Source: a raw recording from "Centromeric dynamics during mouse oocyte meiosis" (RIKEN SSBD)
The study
A collection of confocal time-lapses of mouse oocytes in meiosis, covering SUMO, PIAS ligases, Sgo2 and PP2A at centromeres, and centromeric cohesion. PIAS1 is a SUMO ligase. The record also holds other oocytes expressing this fusion and oocytes expressing a dominant-negative C350S form.

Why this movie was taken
It is one of several recordings of mEGFP-PIAS1, not chosen for what it shows, and may be uneventful. Left panel: fluorescence, mEGFP-PIAS1 in green and H2B-mCherry (chromosomes) in magenta, a maximum projection of 10 planes 2.7 µm apart, so depth is lost. Right panel: transmitted light, middle plane only. Field 30 µm, 0.094 µm per pixel; 103 frames about 9.46 min apart, 0 to 964.4 min. The starting stage is not recorded, and no treatment time is given. Twenty-nine frames are missing and black. Whole-field jumps are probably re-centring. Images are smoothed, gamma 0.8, with fixed contrast per channel, so a weak channel may show mostly background; bleaching is uncorrected.

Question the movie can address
Where is mEGFP-PIAS1 relative to the chromosomes, and do its signal and the chromosomes change over the recording?

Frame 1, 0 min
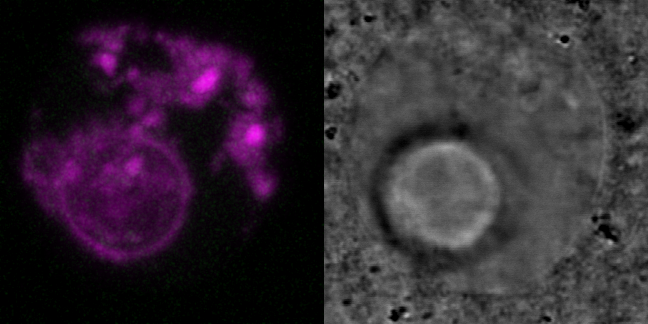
This mouse oocyte is in prophase I, with an intact germinal vesicle (its large nucleus). Transmitted light shows the nuclear boundary, about 23 µm across, enclosing smooth nucleoplasm and one nucleolus of roughly 10 µm, with granular cytoplasm outside. H2B-mCherry shows decondensed bivalents. Some chromatin wraps the nucleolus as a rim, while the rest spreads in clumps toward the nuclear periphery. This resembles a partly surrounded-nucleolus configuration, which in other work accompanies transcriptional shutdown as oocytes finish growth. The brightest foci are probably compact pericentromeric heterochromatin. Signal across the nucleolus may partly be chromatin above or below it, merged by the projection.

In mouse oocytes generally, cAMP signalling holds CDK1 inactive. Once CDK1 activates, the envelope breaks down, chromosomes condense and a spindle assembles. Separase then cleaves arm cohesin at anaphase I, while Sgo2–PP2A protects centromeric cohesin so sister chromatids stay paired until meiosis II. PIAS1 promotes SUMO attachment to target proteins, so its location could hint at where it acts, though not its activity.

Here mEGFP-PIAS1 is faint but nuclear. It is several times brighter inside the germinal vesicle than in the cytoplasm, strongest over the chromatin clumps and the rim around the nucleolus, and weaker in open nucleoplasm. The fusion protein has therefore probably been imported and retained on chromatin. Whether the oocyte is arrested or about to resume meiosis cannot be told from this frame.

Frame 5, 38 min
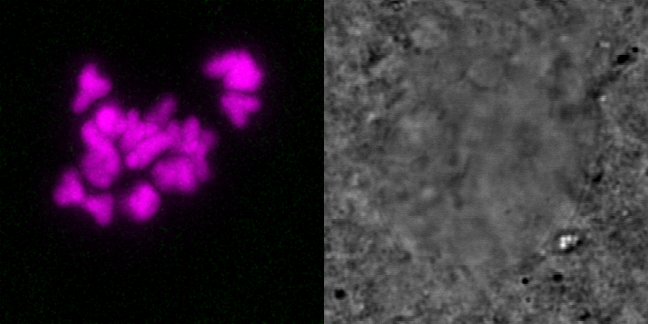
The oocyte has left prophase I: its envelope broke down within the first 9 minutes, and its chromosomes then condensed into compact bivalents. By 9 min the nuclear boundary and nucleolus are gone, suggesting that rising CDK1 activity disassembled both. Resumption was probably already under way at 0 min.

Chromatin condensed more gradually. At 9 min it formed thin threads, many still massed where the nucleolus had been. By 28 min they had shortened into thick rods, one ring-shaped as expected of a bivalent joined by two crossovers, and now they are stubby and sharply bounded. Condensin probably drives this, and denser packing would explain the brighter H2B-mCherry.

Most bivalents cluster centrally with a few outlying and none aligned, consistent with early prometaphase. They lie in a cytoplasmic zone still poor in granules, where a spindle would assemble.

mEGFP-PIAS1 loses its nuclear location with the envelope: the chromatin-associated signal falls to near background by 9 min and stays there, including over the condensing chromosomes. Release from chromatin and dilution of a nuclear pool into the much larger cytoplasm would explain this, although degradation cannot be excluded.

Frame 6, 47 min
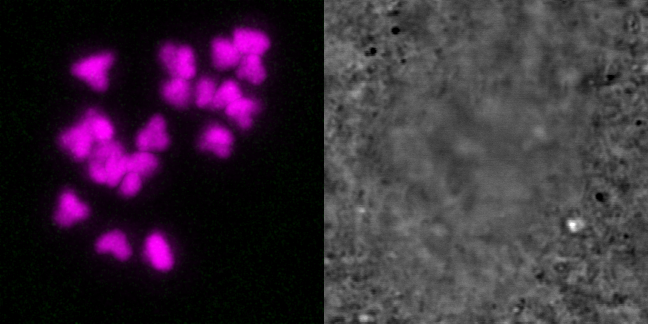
The oocyte is spreading its bivalents apart, an early prometaphase step. The central cluster of 38 min has broken up into smaller groups and single bivalents, leaving wide chromatin-free gaps through the imaged depth. Along one axis the set has lengthened from about 16 to 22 µm, while its width has barely changed, so the bivalents are moving relative to one another rather than being shifted together by re-centring.

In other mouse oocyte studies, microtubules nucleated around the chromosomes form a ball, and chromosomes are pushed to its surface before gathering into a belt. That probably explains this dispersal, but microtubules are unlabelled here and no belt or alignment is visible. Loss of contacts inherited from the nucleolus-associated chromatin could contribute.

Individual bivalents are also more compact, many now triangular or lobed, suggesting continued condensation. The surrounding zone remains granule-poor. mEGFP-PIAS1 still shows no convincing chromosomal enrichment.

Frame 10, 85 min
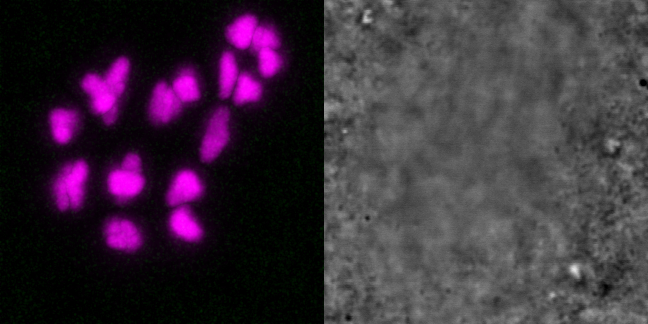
The oocyte has finished separating its bivalents but not yet gathered them, so it is still in early prometaphase I. The packed group left at 47 min came apart by 66 min, leaving about 17 resolvable chromatin bodies. Mouse oocytes have 20 bivalents, so a few probably overlap in the projection. By 85 min the set still spans about 21–22 µm, slightly less than at 66 min, so dispersal has stopped and no belt or plate has formed.

Bivalent outlines have changed too. Several triangular or lobed bivalents are replaced by smooth ovals and rods, some roughly 5 µm long, many with their long axes pointing similarly. This could be early stretching and orientation by microtubules pulling on kinetochores, although rotation in the projection could look the same, and neither spindle nor kinetochores are labelled. The granule-poor zone still surrounds them.

mEGFP-PIAS1 remains near background, so this oocyte gives no evidence yet for or against chromosomal binding.

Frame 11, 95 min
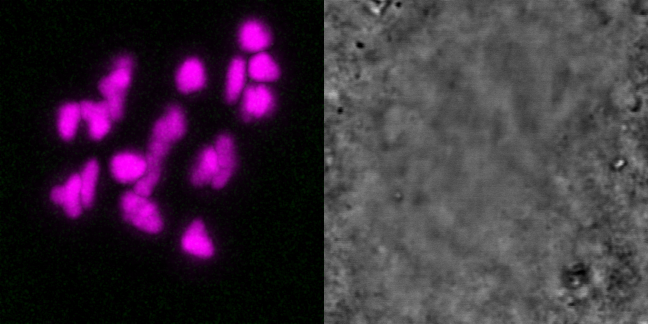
The oocyte remains in early prometaphase I, with its bivalents reshuffling locally but not congressing. The whole set still spans about 21–22 µm, and no belt or plate has formed. Neighbours have changed partners in the middle of the group while a cluster at one edge largely keeps its arrangement, so this is more than re-centring. Microtubule forces acting on individual bivalents probably cause it, though identities cannot be followed securely across a 9-minute gap.

The most striking chromatin is a dim, narrow strand about 8–9 µm long in the centre. It could be one bivalent pulled from opposite ends, with cohesin-held crossovers resisting the tension. Two bivalents lying end to end are at least as likely, because dim bodies lay near both of its ends at 85 min. Either way, it is no evidence of homologue separation.

mEGFP-PIAS1 stays near background, including along this strand.

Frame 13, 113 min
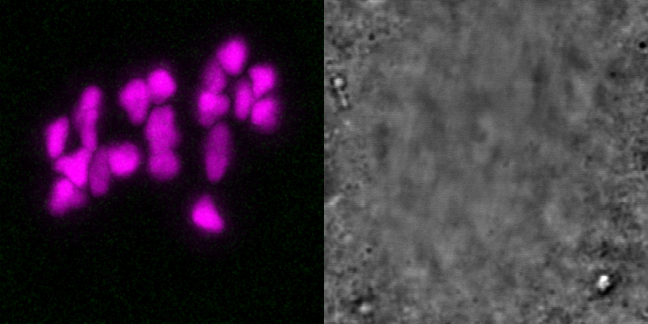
The oocyte may now be starting to gather its bivalents: the set has shortened from about 22 to 18–19 µm along one axis while staying about 21–22 µm across the other. Most bivalents form a loose, tilted band with one triangular bivalent outlying, and the side that held scattered bivalents at 95 min has largely cleared. Several elongated bivalents now lie roughly parallel, pointing across the band. In other mouse oocytes, a prometaphase belt forms as the microtubule ball elongates into a bipolar spindle, which probably explains this. However, rotation of the set in the projection could also flatten it, and this is not yet a metaphase plate.

The 8–9 µm strand is gone. Near its former position lies a thicker body about 7 µm long with a constriction, which favours two bivalents lying end to end, although identity is uncertain across 19 minutes.

mEGFP-PIAS1 remains near background, with no convincing chromosomal enrichment.

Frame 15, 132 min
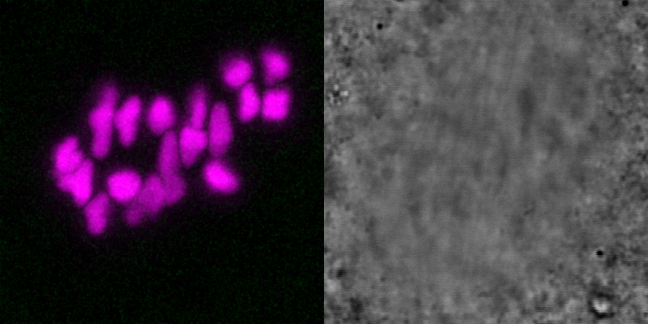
The oocyte continues to gather its bivalents, supporting the start of congression proposed at 113 min. The triangular bivalent then outlying, or one in a similar position, now lies close to its neighbours as a compact oval. This narrows the whole set across the band from about 17 to 14 µm, while its length stays near 23 µm. This is still late-forming prometaphase, not a metaphase plate.

Within the band, bivalents surround a chromatin-free gap several micrometres wide, and many rod-like ones point across the band. In other mouse oocytes, bivalents form a belt around the early spindle's outside, so this may be a ring seen obliquely, with microtubules filling the gap. Chance spacing in the projection is also possible. Four bivalents at one end sit slightly apart, so gathering is uneven.

The parallel, elongated shapes probably reflect opposing pulls resisted by arm cohesion; no homologues have visibly separated. mEGFP-PIAS1 remains near background.

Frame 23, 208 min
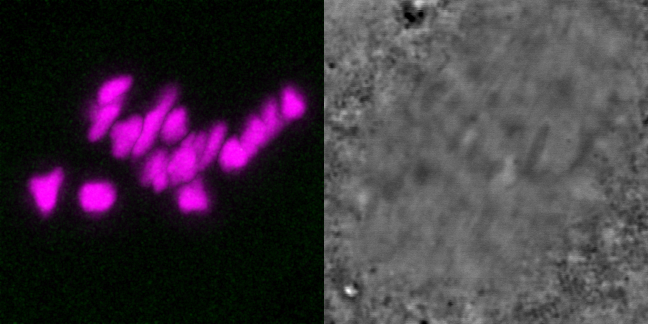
The oocyte first tightened its bivalents into a band and then partly lost that order, so it remains in prometaphase I. By 161 min the central gap had closed and the band had narrowed from about 14 to 10–11 µm while lengthening from roughly 24 to 28 µm. Congression, or the proposed ring turning edge-on, could explain this. By 180 min the band had loosened, and at 208 min it is about 14 µm wide again. A triangular and a rounded bivalent are now separated from the main group at one end, so the gathering noted at 132 min was not steady progress toward a plate.

Many remaining bivalents are elongated and parallel, their shared axis now tilted from its earlier direction. One body is about 7 µm long, perhaps a bivalent under opposing spindle pulls, or two overlapping. In other mouse oocytes, kinetochore attachments are repeatedly broken and remade for hours, which could explain the reshuffling; spindle rotation probably contributes to the tilt. No homologues have visibly separated.

mEGFP-PIAS1 has nearly doubled through the cytoplasm since 132 min, as expected if the oocyte is still translating the fusion. Averaged over all bivalents, its signal is about a fifth above the adjacent cytoplasm, a weak first sign of chromosomal association that no single bivalent shows clearly.

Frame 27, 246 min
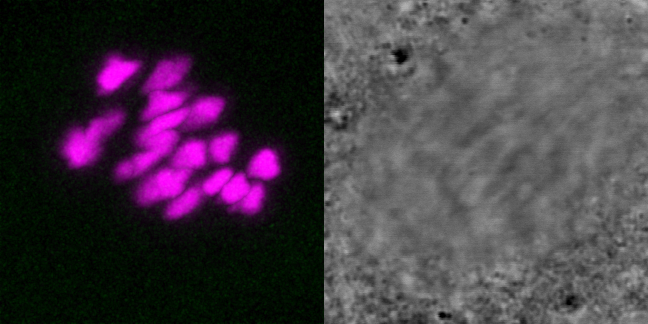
The oocyte has drawn its stray bivalents back toward the group and is probably aligning the set along a bipolar spindle, but it remains in prometaphase I. The triangular and rounded bivalents separated at 208 min lie near the others by 217 min, when the set has already shortened from about 27 to 23 µm. By 246 min it spans about 20 µm, yet is still about 14 µm wide and several layers deep, so no plate has formed.

Nearly all elongated bivalents now share one direction, tilted further by roughly 20°. The long axis of the band turned the same way by about 40°, so rotation of the whole spindle probably contributes, while regathering of the strays reshapes the band as well. Faint transmitted-light striations in the granule-poor zone run parallel to the bivalents. These may be spindle fibres, though bivalents crossing the middle plane could contribute. Shared orientation fits kinetochores pulled toward opposite poles, with intact arm cohesion holding homologues together; none visibly separate.

mEGFP-PIAS1 keeps rising slowly in the cytoplasm, and the bivalents average about a quarter brighter than their surroundings, so weak chromosomal association is growing clearer.

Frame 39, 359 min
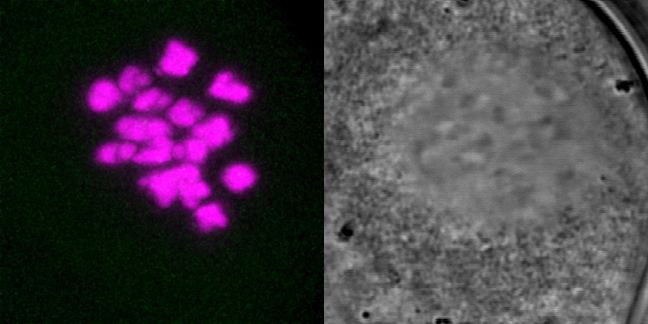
The oocyte has again lost an ordered band of bivalents, leaving it in prometaphase I without a plate. Up to 321 min most bivalents stayed elongated and roughly parallel, despite stray pairs first on one side (265 min) and then at one end (303 min). By 321 min the set was a band about 20 by 11 µm. At 359 min it is about 18 by 16 µm, with several isolated bivalents around it.

Many bivalents now look round, square or lobed. The spindle may have tipped toward the viewer, showing them more end-on; dark spots replacing the transmitted-light striations would fit. Weaker pulling, letting bivalents recoil, is an alternative. No homologue separation is evident.

The oocyte's edge has come into view, about 17 µm from the set's centre at 303 min and 15 µm now, perhaps early spindle migration, though oocyte rotation could contribute.

mEGFP-PIAS1 is now weakly enriched on the bivalents, about a third above the adjacent cytoplasm and spread along them without distinct foci. The cytoplasm itself has brightened by roughly half since 246 min and is dark outside the oocyte, as expected of accumulating fusion protein rather than constant autofluorescence.

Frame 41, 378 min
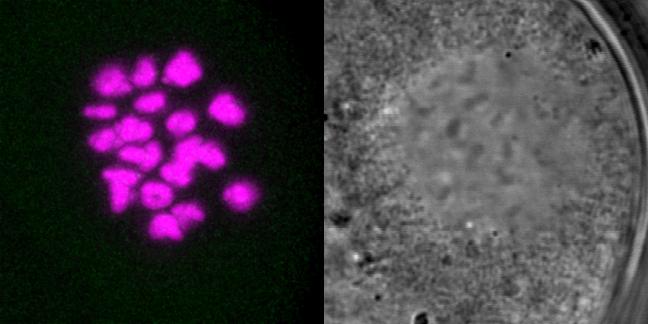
The oocyte is still in prometaphase I, and it has spaced its bivalents out rather than gathering them. The set still covers about 18 by 16 µm, but the crowded clumps of 359 min have opened up, leaving roughly 19–20 resolvable bodies. That is close to the 20 bivalents expected, so homologues have probably not come apart.

Three outer bivalents on the side toward the cortex keep their relative positions while those inside regroup. Local microtubule forces, or tilting of a deep group, could explain this.

One bivalent is now a ring about 3 µm across with a small central hole, as expected if two crossovers still join its homologues. Seen face-on and nearly round, it is not strongly stretched in this view. Many neighbours are also short and lack a common axis, which fits either weak tension or a tipped spindle.

The oocyte's edge lies about 14 µm from the set's centre, slightly nearer, but this change is too small to establish migration. mEGFP-PIAS1 stands roughly 45% above the adjacent cytoplasm over the bivalents, including the isolated ones, so its chromosomal association is now visible on individual bivalents.

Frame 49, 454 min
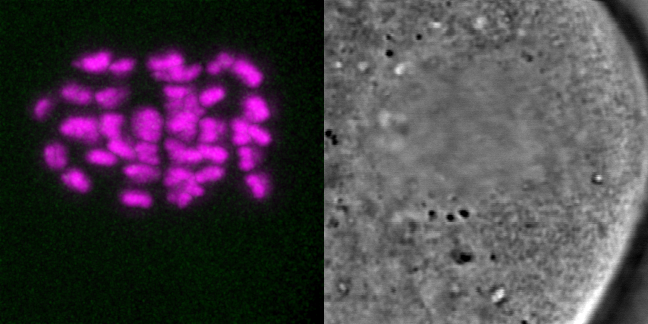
The oocyte has entered anaphase I: its homologues came apart in the roughly 9 minutes before this frame, without the bivalents ever forming a visible plate. From 388 to 444 min outlying bivalents on the cortical side were drawn inward and many stretched along a shared axis toward the cortex, consistent with renewed tension. At 444 min the set was still about 14 by 16 µm.

Now it holds roughly 35 smaller, dimmer bodies, approaching the 40 dyads expected if 20 bivalents split. They spread about 22 µm along that axis. This sudden, widespread change fits separase cleaving arm cohesin after APC/C activation, though neither is labelled; a rotated view would not double the count, and the total H2B-mCherry signal did not rise, so the extra bodies are not chromosomes recorded twice.

Dyads are scattered in at least three groups, not two clean sets, probably because bivalents split from different positions along the spindle. Other oocytes tolerate some misalignment at anaphase, which risks missegregation. No polar body is visible.

mEGFP-PIAS1 has grown steadily on the chromosomes, to roughly 60% above the cytoplasm by 444–454 min, and the separated dyads keep it, some with slightly brighter spots.

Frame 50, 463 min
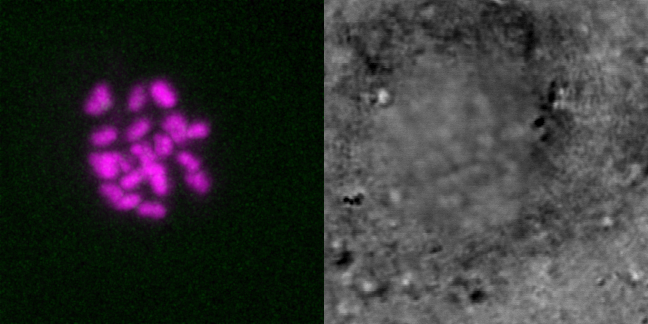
The oocyte has separated its homologues, but this view contains only one daughter set. About 18–20 chromatin bodies remain, roughly half the count at 454 min, in a compact cluster about 12 by 13 µm. The total H2B-mCherry signal and the chromatin area have also fallen to about half. The body sizes resemble the previous dyads, so re-pairing is unlikely, and 20 dyads is what one anaphase I pole should receive.

The oocyte's edge has left the field and the granules no longer match, so the oocyte rotated or the imaging was re-centred. If the spindle now points toward the viewer, the other set could lie beyond the roughly 27 µm imaged depth; it could also lie outside the field. No polar body is visible.

mEGFP-PIAS1 stands roughly 1.7-fold above the cytoplasm over these dyads, continuing its rise on chromosomes, and a few bodies carry small brighter spots. Because the spots sit on some dyads and not others, they suggest local loading rather than uniform coating, though depth differences could contribute.

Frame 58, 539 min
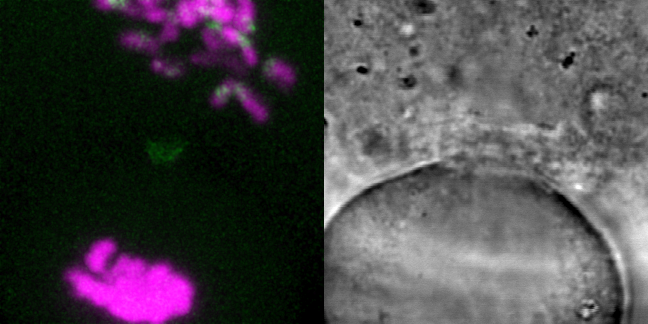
The oocyte has divided its chromosomes and extruded the first polar body, although the two cells are still linked at a midbody. The single dyad set seen after anaphase packed tightly by 482–492 min. By 520 min a rounded, membrane-bounded polar body is present with a clumped chromatin mass inside it and the oocyte's set roughly 24 µm away. By 539 min the oocyte set has loosened into individual dyads, as expected on entry into prometaphase II, with no nuclear envelope visible. The single cluster through 501 min was therefore probably a view along the spindle.

mEGFP-PIAS1 now has two strong locations. A faint crescent beside the packed chromosomes at 482 min brightens to a patch about 5–6 µm across by 492–520 min, when it lies between the two sets, and narrows to under 4 µm at the cell–polar body boundary by 539 min: probably the spindle midzone narrowing into a midbody. Meanwhile the packed set reached about twice the cytoplasmic signal by 492–501 min, and bright PIAS1 patches now mark the oocyte's dyads. Many sit at dyad margins or ends, which could be pericentromeric chromatin, but centromeres are unlabelled. Polar-body chromatin carries only a diffuse signal, under twofold above its cytoplasm, perhaps reflecting different cell-cycle states.

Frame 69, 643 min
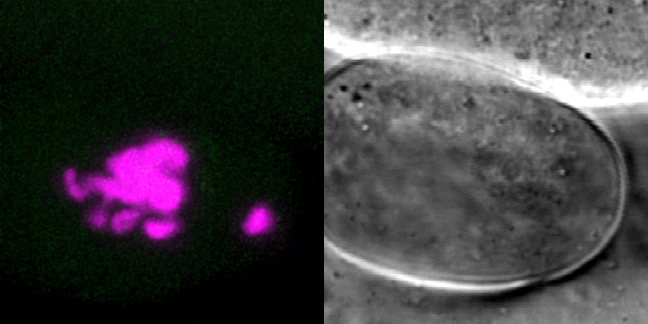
The polar body has sealed off from the oocyte, and its midbody is being dismantled. By 558 min a continuous membrane crosses the boundary, and from 577 min a clear gap parts the two cells in the middle plane. The mEGFP-PIAS1 patch spreads into a thin arc by 577 min, on the polar body's side of the gap, and from then on only a faint fibrous arc caps the polar-body chromosomes. This is expected if midzone microtubules disassemble after cytokinesis, with the polar body perhaps inheriting a remnant.

Polar-body chromosomes stay condensed, with no nucleus visible. They came within about 1 µm of the PIAS1 patch by 558 min, then loosened; one body separated by 605 min and now lies about 6 µm from the mass. Residual microtubule forces or cytoplasmic flow could move it. They carry diffuse PIAS1, less than twofold above their cytoplasm, but no bright patches.

Oocyte dyads are brightest in PIAS1 at 548–558 min, when short rods and patches lie on them and in places extend just beyond the chromatin. Dyads still in view are dimmer by 577–586 min. They lie beside a striated, granule-poor zone at 558–577 min that is probably a forming meiosis II spindle. They then left the field, so their later state is unknown.

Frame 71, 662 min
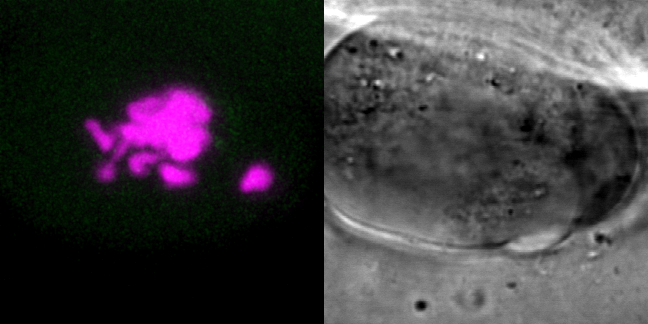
The polar body keeps its chromosomes condensed and largely in place, but the stray one has drifted back toward the rest. The gap between it and the nearest neighbour has shrunk from about 6 to 4 µm, whereas most of the clump kept its overall arrangement while shifting with the stray, probably mainly through re-centring or cell rotation. This reversal argues against steady ejection and fits slow drift, weak residual microtubule forces or a changed viewing angle.

On the clump's side away from the stray body, individual rods and a hook-shaped body are now easier to resolve. They are probably dyads turning or loosening slightly, not decondensing, since no nucleus has formed.

In transmitted light, a curved boundary and darker crescent now mark off the polar body's end beneath the stray chromosome. This may be a membrane bulge or early fragmentation, though a different optical section could also produce it. mEGFP-PIAS1 remains diffuse over the chromatin, without bright patches, but a faint fibrous arc of it caps the clump on the side facing the oocyte and that cell end, and may be a remnant of the midzone or midbody.

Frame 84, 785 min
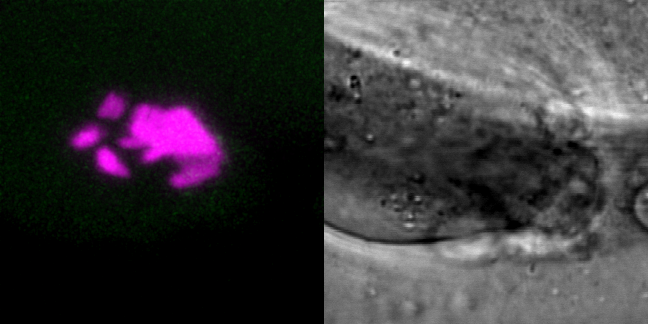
The polar body has gathered its stray chromosome back into the main group while one of its ends deforms. The gap to the nearest chromatin shrank to about 2 µm by 681 min and under 1 µm by 700 min, and at 709–728 min the body touches the mass. It then formed the tip of a curved mass at 747 min, was resolved as a rod at 766 min, and now overlaps the mass again.

The rounded clump became a crescent, its convex side facing the polar body's end. That end drew closer and turned ragged and vesicle-like by 766 min, suggesting blebbing or early fragmentation, as first polar bodies often show. Cortical deformation may be pushing the chromosomes, although residual microtubules or rotation could contribute. They remain condensed, with no nucleus, and three bodies now stand apart on the opposite side.

The mEGFP-PIAS1 arc follows the crescent's convex edge, brightening to a maximum near 728 min and fading again by 785 min. Because it tracks the chromatin edge facing the deforming end, it may be a midbody remnant or cortical material pressed against the chromosomes; discrete chromosomal foci are still absent.

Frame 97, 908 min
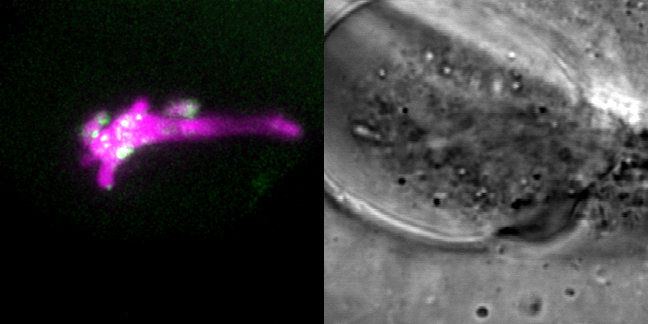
The polar body has drawn part of its condensed chromatin into a long tail, and mEGFP-PIAS1 has now concentrated on that chromatin. The crescent became a wedge reaching the ragged cell end by 823 min, when the set spanned about 17 µm. It reached nearly 20 µm by 841–860 min and about 22 µm by 889 min, with a tail roughly 2 µm wide, and then barely lengthened. Detached bodies are still recognisable at 860 min; by 889–908 min some have merged with the mass, while rounded bodies dim in H2B-mCherry lie beside it. Cortical contraction or deformation could be dragging chromatin, though residual microtubules are possible; no round nucleus has formed.

Stretching came first. PIAS1 is only a faint spot at the thick end at 823 min, a small cluster at 841 min and plain foci by 860 min, which then brighten several-fold and stud the thick end, with few along the tail. The polar body's cytoplasmic PIAS1 falls by about half meanwhile, whereas the oocyte's does not, so protein already present is probably moving onto chromatin. A focus at one rod's tip would fit pericentromeric chromatin, but falling CDK1 activity or DNA damage, to which PIAS1 localises in other cells (PMC9023290), could also explain recruitment. A separate faint PIAS1 patch near the cell end since 804 min may be cortical or a midbody remnant.

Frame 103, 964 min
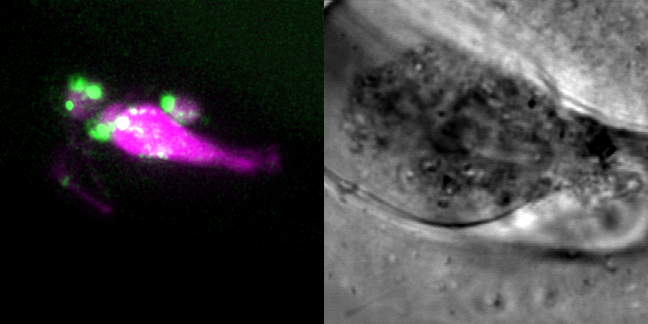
The polar body has remodelled its condensed chromosomes into a smooth, nucleus-like mass, probably as M phase ends or as the cell degenerates. Separate rods still project at 917 min, but by 936 min the thick end is a smooth teardrop. By 964 min the main mass and its tail span about 16 µm, so stretching has partly reversed. The rods have given way to faint, thin threads nearby.

Small rounded bodies, dim in H2B-mCherry, still lie beside the mass. They may be micronuclei, though no envelope is labelled.

mEGFP-PIAS1 rises sharply there, forming caps and spots up to about 2 µm wide, while finer foci persist in the main mass. Over the same time PIAS1 almost disappears from the polar body's cytoplasm but stays steady in the oocyte's. Import into re-forming nuclei would explain both changes, as would binding to damaged DNA, aggregation, or leakage of the unbound protein from a dying cell; pericentromeric binding alone now seems insufficient. The cytoplasm bulges into a clear bleb by 917–936 min, then looks darker and disrupted, favouring degeneration. The oocyte's own chromosomes remain out of view.

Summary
Maturing mouse oocytes condense their bivalents, pull homologues toward opposite spindle poles against arm cohesion, then release that cohesion and discard one set in a polar body. This oocyte's nuclear envelope broke down by 9 min and compact bivalents formed by 38 min. They dispersed by 47–66 min, then repeatedly gathered, loosened and reoriented (113–444 min) without a clear plate in the available views. Spindle rotation probably contributed, but microtubules were unlabelled.

Homologues separated between 444 and 454 min: about 35 smaller bodies replaced roughly 20 bivalents, and one half-sized set was in view at 463 min. A polar body was present by 520 min and sealed off by 558–577 min. Oocyte dyads stayed condensed beside a probable meiosis II spindle until they left view after 586 min; their later fate is unknown. Polar-body chromosomes remained condensed for hours, stretched from 823 to 889 min, then became a smooth, tailed mass with small bodies beside it by 964 min, as the cytoplasm became disrupted, probably through degeneration.

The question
The movie answers it in outline. mEGFP-PIAS1 starts in the germinal vesicle, strongest over chromatin, and loses that location at envelope breakdown (0 to 9 min). It then accumulates slowly through the cytoplasm and becomes weakly enriched on bivalents: about a fifth above cytoplasm at 208 min, a third at 359 min and 60% at 444–454 min, reaching twofold on the packed anaphase set at 492–501 min. Bright patches mark oocyte dyads by 539 min, peak at 548–558 min and dim on the dyads still visible at 577–586 min. Polar-body chromatin carries only diffuse signal until foci grow from 841–860 min, becoming large caps and spots by 964 min. PIAS1 also occupies a probable midzone, then midbody, at 482–577 min, and a faint arc persists beside the polar-body chromosomes. Thus both signal and chromosomes change. Another oocyte with the same fusion repeats the nuclear start, slow enrichment, midzone patch and bright dyads, whereas one C350S oocyte starts nuclear but shows no chromosomal enrichment. Centromere binding remains unproven without a centromere marker, and projection prevents secure three-dimensional colocalisation.

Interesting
1. PIAS1 forms a crescent from 482 min that lies between the two sets at 520 min and narrows at the oocyte–polar body boundary by 539 min. SUMO ligase may act at the midzone. The position is fairly certain, the structure probable and any function unknown. Tubulin and Aurora B labelling and endogenous PIAS1 staining would test this.

2. Chromosomal PIAS1 rises slowly in meiosis I and then jumps on oocyte dyads, while polar-body chromosomes stay diffuse. More fusion protein, altered CDK1 activity or ligase-dependent retention could explain this; the single C350S comparison favours the last. Confidence is moderate. Full-depth stacks with centromere labels, more C350S oocytes at matched expression and CDK1 inhibition would help.

3. Late PIAS1 gathers strongest in and beside small, H2B-dim bodies next to the polar-body mass, as it disappears from that cell's cytoplasm but not the oocyte's. Import into re-forming nuclei or micronuclei, damaged chromatin, or aggregation and leakage in a dying cell are all plausible. The accumulation is clear, its cause uncertain. Lamin, γH2AX and SUMO staining, viability dyes and an mEGFP-only control would separate these possibilities.

